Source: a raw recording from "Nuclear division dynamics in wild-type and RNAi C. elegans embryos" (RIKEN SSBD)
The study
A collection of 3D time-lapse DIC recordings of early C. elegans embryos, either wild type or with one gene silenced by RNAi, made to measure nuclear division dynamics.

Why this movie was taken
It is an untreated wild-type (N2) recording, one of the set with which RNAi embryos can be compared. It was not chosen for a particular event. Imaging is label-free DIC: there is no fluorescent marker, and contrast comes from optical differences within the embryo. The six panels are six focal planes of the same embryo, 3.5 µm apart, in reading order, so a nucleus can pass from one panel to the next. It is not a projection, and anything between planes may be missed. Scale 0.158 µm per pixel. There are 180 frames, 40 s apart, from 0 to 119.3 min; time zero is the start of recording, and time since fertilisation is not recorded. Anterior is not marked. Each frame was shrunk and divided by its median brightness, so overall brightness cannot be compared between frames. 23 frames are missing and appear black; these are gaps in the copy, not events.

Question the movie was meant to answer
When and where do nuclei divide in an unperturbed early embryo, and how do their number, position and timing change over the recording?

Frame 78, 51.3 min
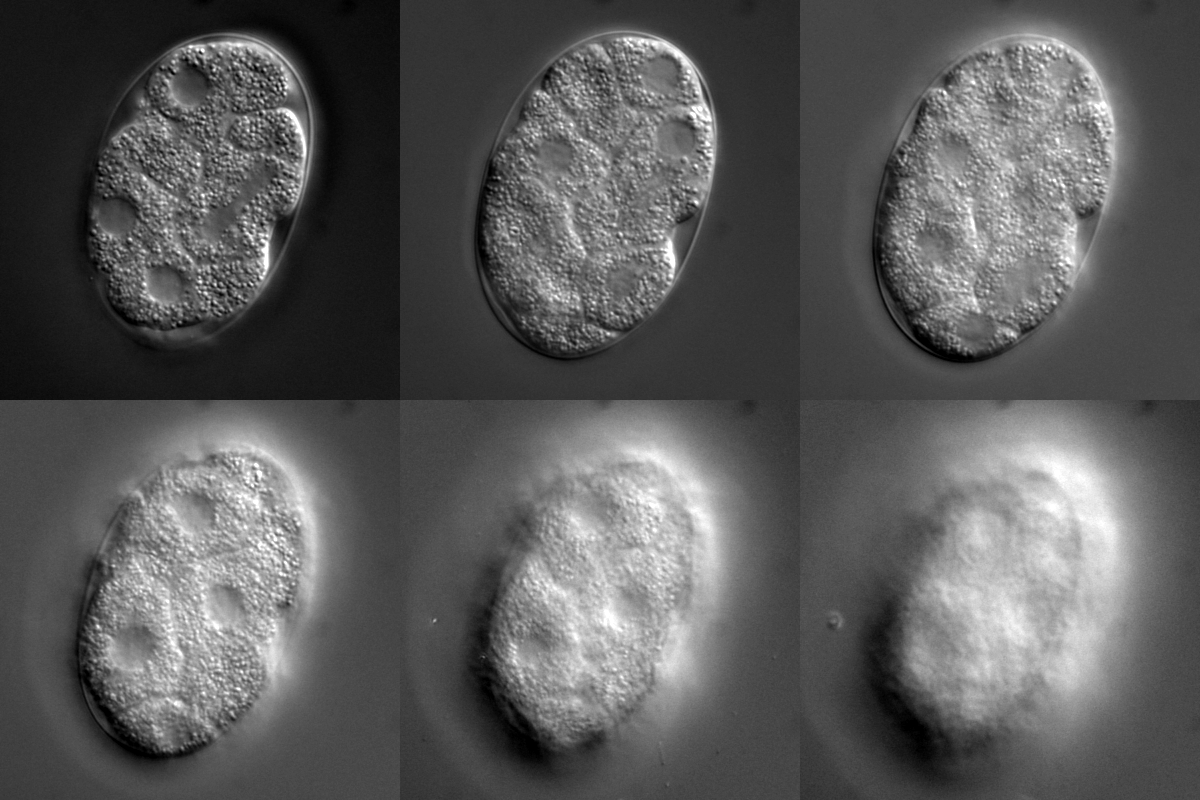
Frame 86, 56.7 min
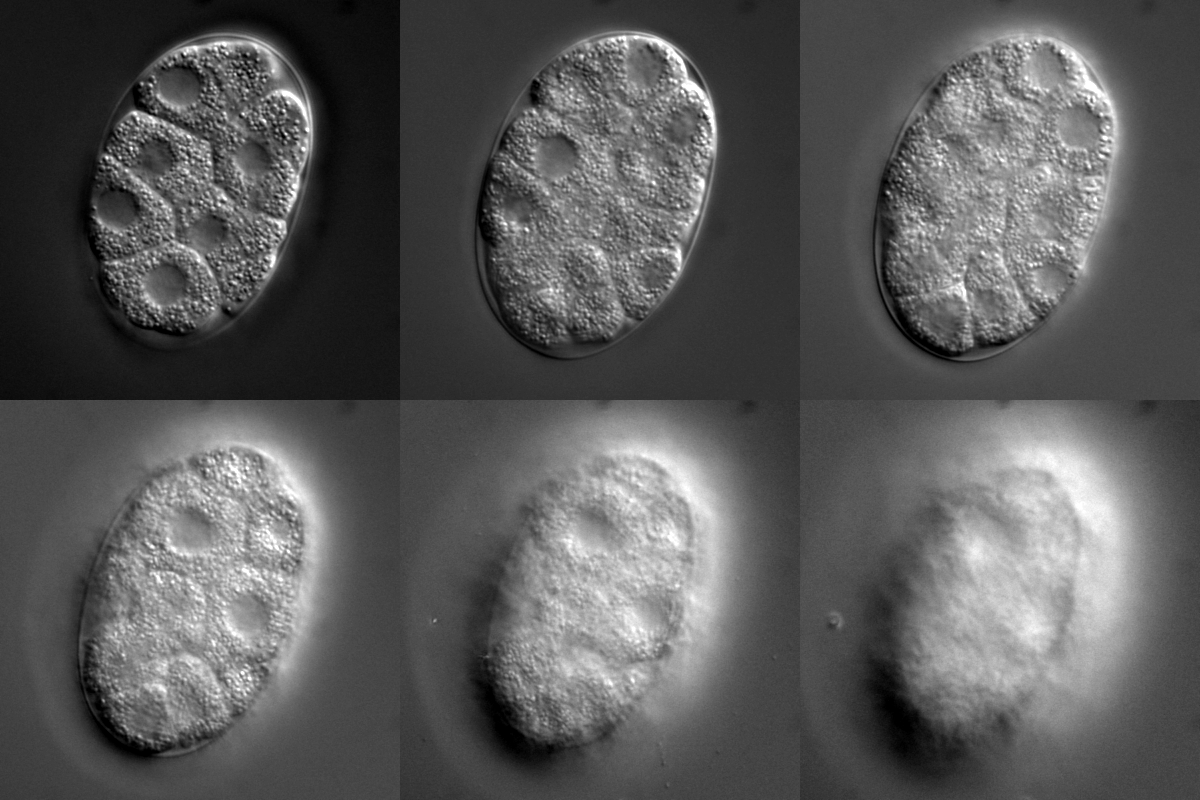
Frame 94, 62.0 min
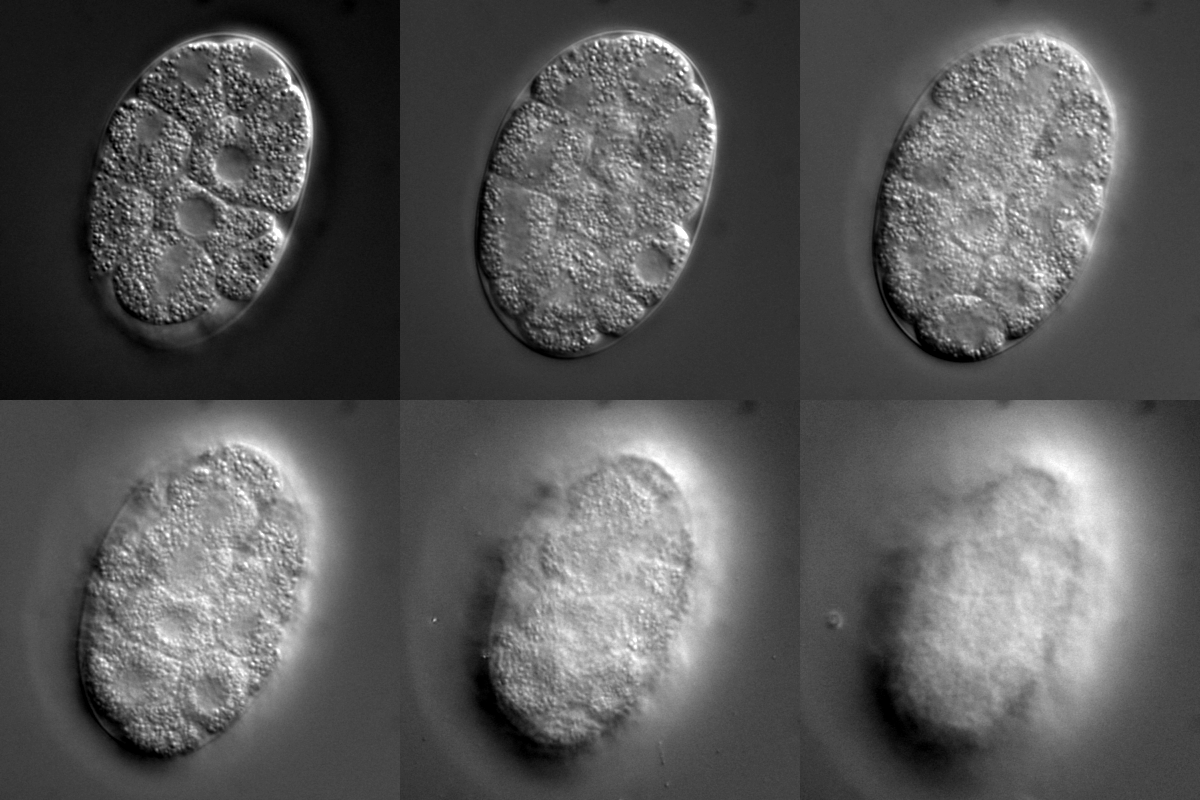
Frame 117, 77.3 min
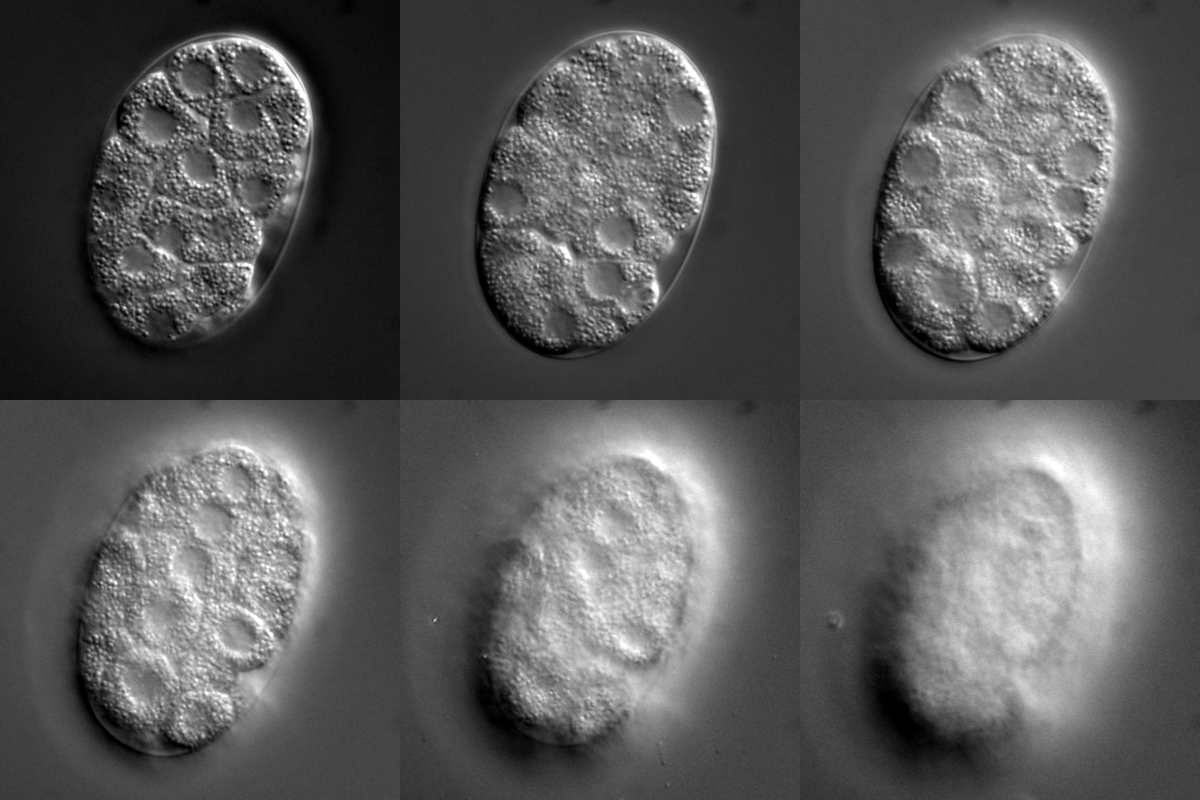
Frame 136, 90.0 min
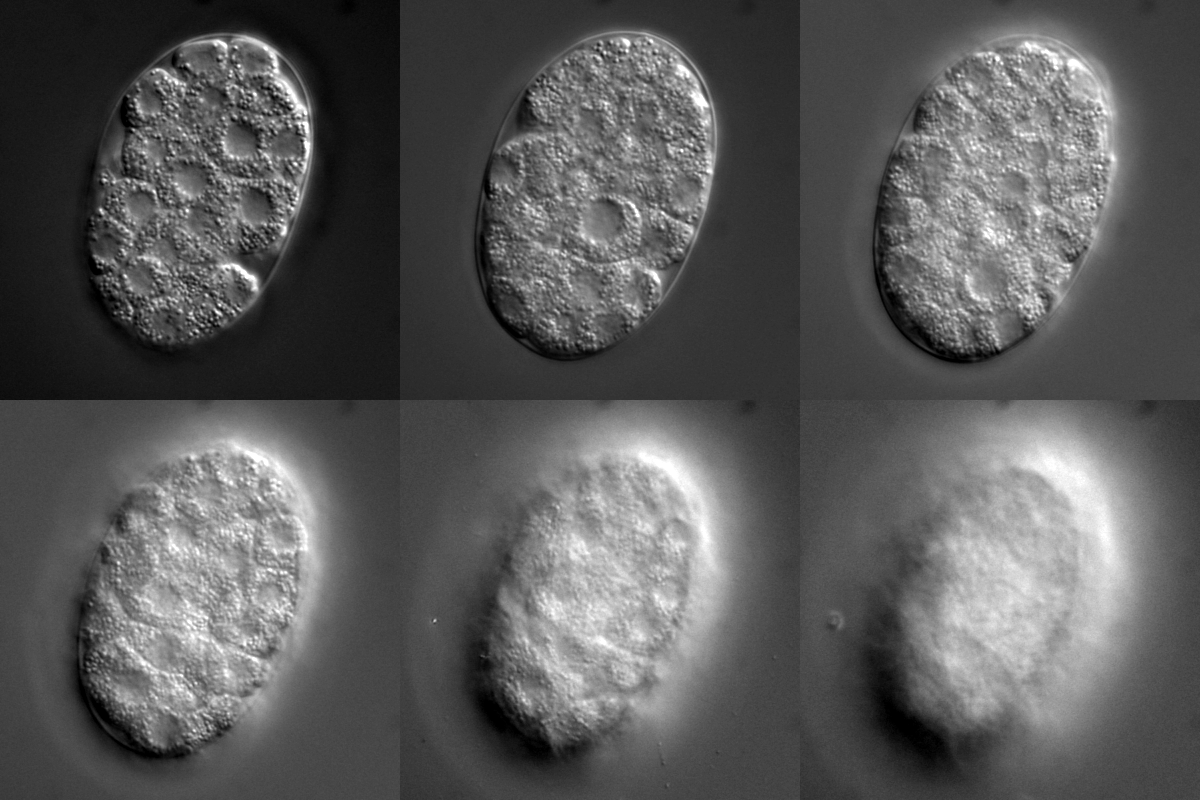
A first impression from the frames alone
Two rounds of MS-lineage mitosis are each followed by a ventral gap, but only the second gap persists. Seen: a ventral notch opens when MS and E round up and divide (51.3-54.0 min) and has mostly flattened by 56.7 min as the daughters spread. The gap that opens while MSa and MSp finish mitosis (about 72-77 min) instead stays and deepens at 77-84 min, and is still a cleft at 92-105 min. Established: Ea and Ep ingress by apical actomyosin contraction while their MS neighbours leave mitosis. Inference: the first opening acts as an internal control. Mitotic rounding alone gives a short, reversible gap, so the lasting one needs a second process, probably E-cell contraction or delayed neighbour spreading. Rounding might only unlock it.

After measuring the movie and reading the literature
Two ventral gaps: cleavage furrow, then gut-cell ingression
In this worm embryo a brief notch on the belly side is probably the cleavage furrow of one dividing cell, while the longer-lasting gap that appears about 20 minutes later lies over a probable gut-precursor cell sinking inward, which is ordinary, already described gastrulation.

Both gaps reported in this wild-type embryo are visible, but the comparison built on them is weaker than it looked. Lineage, membrane and myosin were not marked and nothing was perturbed, so cause is untested.

The first gap opens at frame 78 (51.3 min), during MS anaphase, and closes by about frame 83-84. It was absent at frames 76-77, when MS was already in mitosis. At frame 80 it runs between the separating daughter nuclei. I read it as the MS cleavage furrow. Against this, the spindle bisector lies 2.7 um from the notch at frame 78 but 4-5 um away at frames 76-77, and frame 79 is missing. E divides at about the same time, so this is no clean control.

The second, larger gap grows from about frame 110 (72.7 min), after MSa/MSp anaphase, and lasts to about frame 129 in plane 2. It overlaps the first gap's position at onset and then centres further posterior. It overlies a probable E daughter: its nucleus, the only one tracked, stays 7.7-7.8 um from the ventral contour until frame 106 and reaches 15.5 um by frame 136. Its ventral face retracts and neighbours meet over it. This fits Ea/Ep ingression.

Several measurements count against the reader. The broad gap closes near frame 130; what remains is a narrow, fluctuating plane-1 cleft, which widens again after another MS-lineage mitosis. A shallow space over MSa/MSp appears from about frame 100, before their anaphase, in most settings of the measurement but not at d0=10.

One of three further wild-type movies repeats a short-then-long sequence, with early shallow opening about 7 min before the inferred MSa/MSp division, and with an equally large gap before MS divides at all. Two movies could not be scored.

The frames are single planes, neither projected nor averaged, so projection did not create the gaps. But only two of six planes were measured, planes are 3.5 um apart, frames 79, 112 and 115 are black, and areas change with shell offset; exact onset, size and closure could be affected.

The biology is published: Ea/Ep contraction rises about 18 min after birth as mesodermal neighbours leave mitosis, and neighbours then cover them (PMC3583717); later work times internalisation from MSa/MSp division (PMC10081768). Here the nucleus starts inward about 18 min after birth. What is left as new is a descriptive DIC gap trace in one embryo with one rough repeat. Gating by neighbour mitosis is neither tested nor favoured.

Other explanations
A. MS-lineage rounding with slow re-spreading. For: both gaps enlarge near anaphase; late re-opening follows MS-lineage mitosis. Against: the second gap overlies a cell that is not dividing and whose nucleus moves in 7.8 um. Sole cause about 0.10; contribution likely.
B. Fluid redistribution after divisions elsewhere. For: in 030212_02 a gap of about 32 um2 opens at f66-72 before MS divides, and the shallow early part of the second gap follows AB divisions in both scored embryos. Against: in the main movie shell position is stable and the E nucleus moves in. Fluid must fill the gap in any case; sole cause of the large phase about 0.07.
C. Plane, threshold or focus artefact. For: areas, onset and even detection depend on offset. Against: both large gaps are visible by eye in two planes. About 0.03.
D. Neighbour spreading delayed independently of ingression: not separable here; published ablation found spreading needs Ea/Ep contraction. About 0.05.

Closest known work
Nearest: PMC3583717 (opened passages). Same: Ea/Ep internalise with apical NMY-2 contraction rising about 18 min after birth as mesodermal neighbours exit mitosis; neighbours cover them and need that contraction; division in the surface layer re-exposes apical surfaces, which reseal, a possible parallel for late re-opening. Differs: fluorescence, no fluid-gap area.
PMC10081768 (opened passages). Same: internalisation timed from MSa/MSp furrow or MSxx birth, with uncoupled contractions first. Differs: molecular coupling.
PMC10016700 (abstract only): later ventral cleft closure.
Left as new: only a DIC description of gap area around two divisions in one embryo, with a rough repeat in one more.

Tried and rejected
Whole-embryo texture mask filled up to the shell and missed the gaps. Plane-2 measure at d0=10 read about zero where a gap is visible, so that null was not used and offsets 8, 12 and 15 were run. My first draft said the gaps do not share a site and that the early space was hardly present at d0=8; the measurements do not support either, and both are corrected. Ventral profile in 030207_02 and 030218_04 not identified. Not run: the second E daughter, E nucleus in 030212_02, z position, all-arc comparison with other mitoses, RNAi movies.

